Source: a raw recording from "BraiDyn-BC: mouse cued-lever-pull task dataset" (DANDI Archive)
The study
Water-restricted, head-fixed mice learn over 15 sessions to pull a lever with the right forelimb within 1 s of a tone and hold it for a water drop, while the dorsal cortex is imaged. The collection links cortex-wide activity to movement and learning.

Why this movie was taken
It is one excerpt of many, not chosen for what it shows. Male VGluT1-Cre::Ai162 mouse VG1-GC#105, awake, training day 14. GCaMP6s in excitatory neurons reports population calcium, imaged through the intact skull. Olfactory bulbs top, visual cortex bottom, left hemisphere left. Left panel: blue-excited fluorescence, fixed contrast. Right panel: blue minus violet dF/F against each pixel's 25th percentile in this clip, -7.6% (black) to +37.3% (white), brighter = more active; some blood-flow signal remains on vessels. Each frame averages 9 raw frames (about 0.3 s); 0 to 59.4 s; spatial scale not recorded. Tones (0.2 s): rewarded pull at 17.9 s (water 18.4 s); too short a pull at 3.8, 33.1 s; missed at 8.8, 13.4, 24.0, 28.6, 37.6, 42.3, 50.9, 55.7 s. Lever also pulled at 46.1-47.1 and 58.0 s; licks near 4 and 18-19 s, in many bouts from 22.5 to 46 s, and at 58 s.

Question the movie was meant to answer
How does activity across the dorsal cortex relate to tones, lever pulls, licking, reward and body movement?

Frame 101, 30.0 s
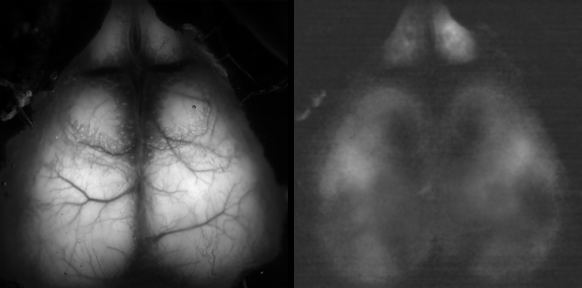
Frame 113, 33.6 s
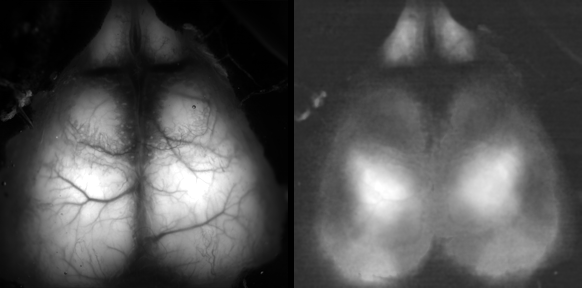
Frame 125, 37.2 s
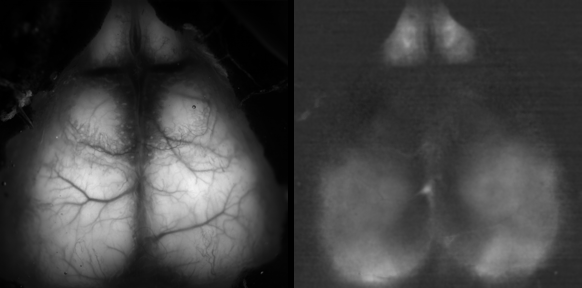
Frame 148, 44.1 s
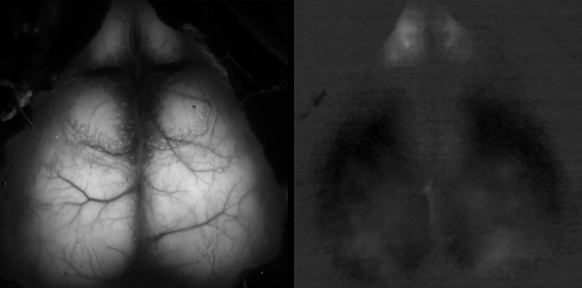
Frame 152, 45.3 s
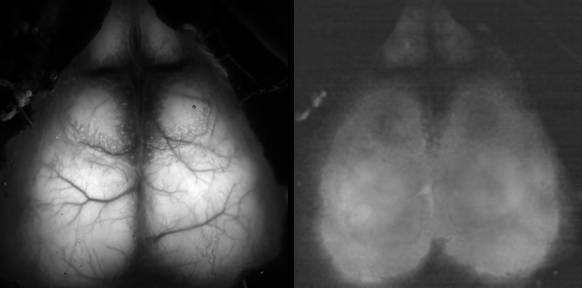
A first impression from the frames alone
The territory strongest during licking is the deepest focal hole just before two frontal-lateral bursts. At 23.7, 25.2 and 28.8 s compact lateral foci dominate during the licking epoch. At 50.7 and 57.6 s the most suppressed foci in both hemispheres sit in about the same place, while paired medial frontal ovals and a midline strip are slightly raised. In each case a frontal-lateral burst follows in the next frame (51.0 and 57.9 s). The first burst coincides with a missed tone and the second with an uncued pull, so the shared precursor is not explained by a shared event. It could be a preparatory withdrawal of sensory drive, or a slow undershoot after the licking epoch that happens to precede both bursts.

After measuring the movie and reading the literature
Quiet-brain dark patch often precedes frontal activity bursts
In one still mouse, a recurring pattern in which touch-sensing cortex that is bright during licking and movement becomes the darkest spot was usually followed within 0.6 s by a rise in frontal activity (11 of 13 fresh episodes), but most frontal bursts came without it, it did not single out lever pulls, and its cause is untested.

The tests that matter most could not be run: no behaviour video, no 30 Hz data, no whole session, no somatotopic map. Cause and mechanism are therefore untested, and the counts below concern one mouse.

What is seen: when this mouse licks and moves, a bilateral patch of anterolateral parietal cortex (paw or mouth somatosensory cortex, inferred) is among the brightest places. The same patch is the darkest focus at 50.7 and 57.6 s, one frame before frontal-lateral bursts. Hole and lick peaks lie 7-13 pixels apart; the maps are inversely correlated, -0.83 and -0.76. The named holes are unclipped and survive re-referencing; in raw blue the second is weak. "Deepest" applies to space, not time: the patch was lower earlier. It also follows body movement (0.76) at least as well as licking (0.60).

Does the pattern foretell bursts? Excluding the two discovery events, 11 of 13 episodes in three movies of this mouse (4/4, 2/4, 5/5) were followed by a frontal rise, against 4.6 expected from frames matched on frontal and global level. Conversely, only 10 of 56 frontal bursts had it beforehand, and it was not above chance before pulls in any of the three movies. In three other mice the association is weak: 0.12, 0.28, 0.13.

Undershoot after licking is unlikely. The pattern occurs at 6.6 s, before the long lick epoch, and in a day-1 resting movie over 20 s after its only licks.

Preparatory withdrawal of sensory drive is not excluded but not favoured. The hole adds information beyond medial frontal level in two of this mouse's three movies (-0.37 each) but not in the main movie (-0.09) or other mice. I also tested my own first idea, that medial cortex rises first and the rise spreads: the two change together, without a consistent lead, in six of six movies, so I dropped it.

Could processing create it? Percentile baselines do not; the template association persists in uncorrected blue fluorescence (0.35, 0.41, 0.29). Averaging to 0.3 s can place early tone or movement effects inside the "precursor" frame: the 50.9 s tone may fall in frame 170, and the paper reports paw movement before lever onset in one session. A one-minute excerpt, and thresholds chosen after looking, limit the statistics.

The best account is a recurring quiet-state pattern of ongoing cortical activity from which frontal rises are more likely. The text and captions read in the source paper do not report it. The nearest paper opened, PMC9671502, shows a negative phase before self-initiated pulls; what is left as new is the focal, single-frame, pull-unselective version in one mouse.

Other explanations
1. Preparatory withdrawal of somatosensory drive (about 15%). For: 11 of 13 episodes precede a frontal rise; hole-specific term in 2 of 3 movies of this mouse; one uncued pull (58.0 s) follows. Against: pre-pull template strength not above chance in 3 of 3 movies of this mouse (p=0.08, 0.40, 0.57; template >0.5 before 2 of 26 pulls tested, one of them the discovery event); only 10 of 56 bursts preceded; hole term absent in main; hole no longer deepening at 57.6 s, merely level at 50.7 s.

2. Slow undershoot after licking (about 3%). Against: occurs before the long lick epoch and in rest with almost no licking; interrupted by a rise to about 0 at 50.1 s and back. A brief fall after the 4-5 s activity could contribute at 6.6 s.

3. Projection, baseline or haemodynamic artefact (about 4%). The template association persists in uncorrected blue in this mouse (0.35, 0.41, 0.29) and the named holes survive re-referencing. Violet was not available separately.

4. Regression to the mean or frequent bursts. Explains part (4.6 of 13 expected by matching), not all.

5. Tone timing. First burst may be tone-evoked; in rec_16130669 the template precedes tones above chance. Tones are delayed by pulls, favouring stillness. Dropping pre-tone frames leaves the association (0.31, 0.59), and the resting movie has no tones (5 of 5).

6. Early unrecorded movement. In the paper's example session forepaws and nose move before the lever. Cannot be tested without video.

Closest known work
PMC9671502 (Mitelut 2022; opened, passages read), nearest. Same: head-fixed mice, lever pulls, widefield calcium; a negative (inhibitory) phase before self-initiated pulls and less body movement beforehand; somatosensory-limb cortex generally the most informative single area. Differs: starts about 5 s before, averaged over many trials, aligned to pulls. Left as new: a focal somatosensory low in single frames, overlapping the lick-active patch, followed within 0.6 s by frontal rises without selectivity for pulls (one mouse).

PMC8285666 (Esmaeili 2021; opened, passages read). Same: orofacial sensorimotor cortex transiently suppressed while adjacent secondary motor/ALM activity rises. Differs: evoked by a whisker cue to withhold licking; causal tests; not spontaneous stillness.

PMC5328594 (listing only, not opened). Spontaneous cortical motifs in anesthetized and awake mice; spike-triggered, no lick/lever task.

PMC12307678 (source, opened). Same data; text and captions read do not describe this pattern.

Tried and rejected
- Medial-first, then lateral spread: my own first reading; no consistent lead in 6 of 6 movies. Dropped. At 0.3 s per frame a faster lead could be missed.
- 25th-percentile baseline shift: re-referencing leaves the holes.
- Clipping or repeated frames: none repeated; named frames unclipped.
- First circular-shift p in main: circular, because the template came from two of its own episodes; removed in checks.
- Hole-only prediction: main -0.10 (p=0.44), other6 -0.46 (p<0.01), other4 -0.40 (p=0.01), other mice -0.03, -0.22, -0.02 (p 0.76, 0.09, 0.92).
- Template specificity: among 90 quiet-frame templates, 96th percentile in other6, only 84th in other4.
- No-pretone test in other mice: -0.17, 0.20, 0.16.
- Pull prediction: none significant.
- Choices made after looking: r>0.5 and rise>5 thresholds; the 11-of-13 count treats episodes as independent.
- Positive control: the search recovers the two visible episodes at r=0.91, but these are the training frames.
- Not run: whole session, behaviour video, 30 Hz data, atlas registration (not available here).

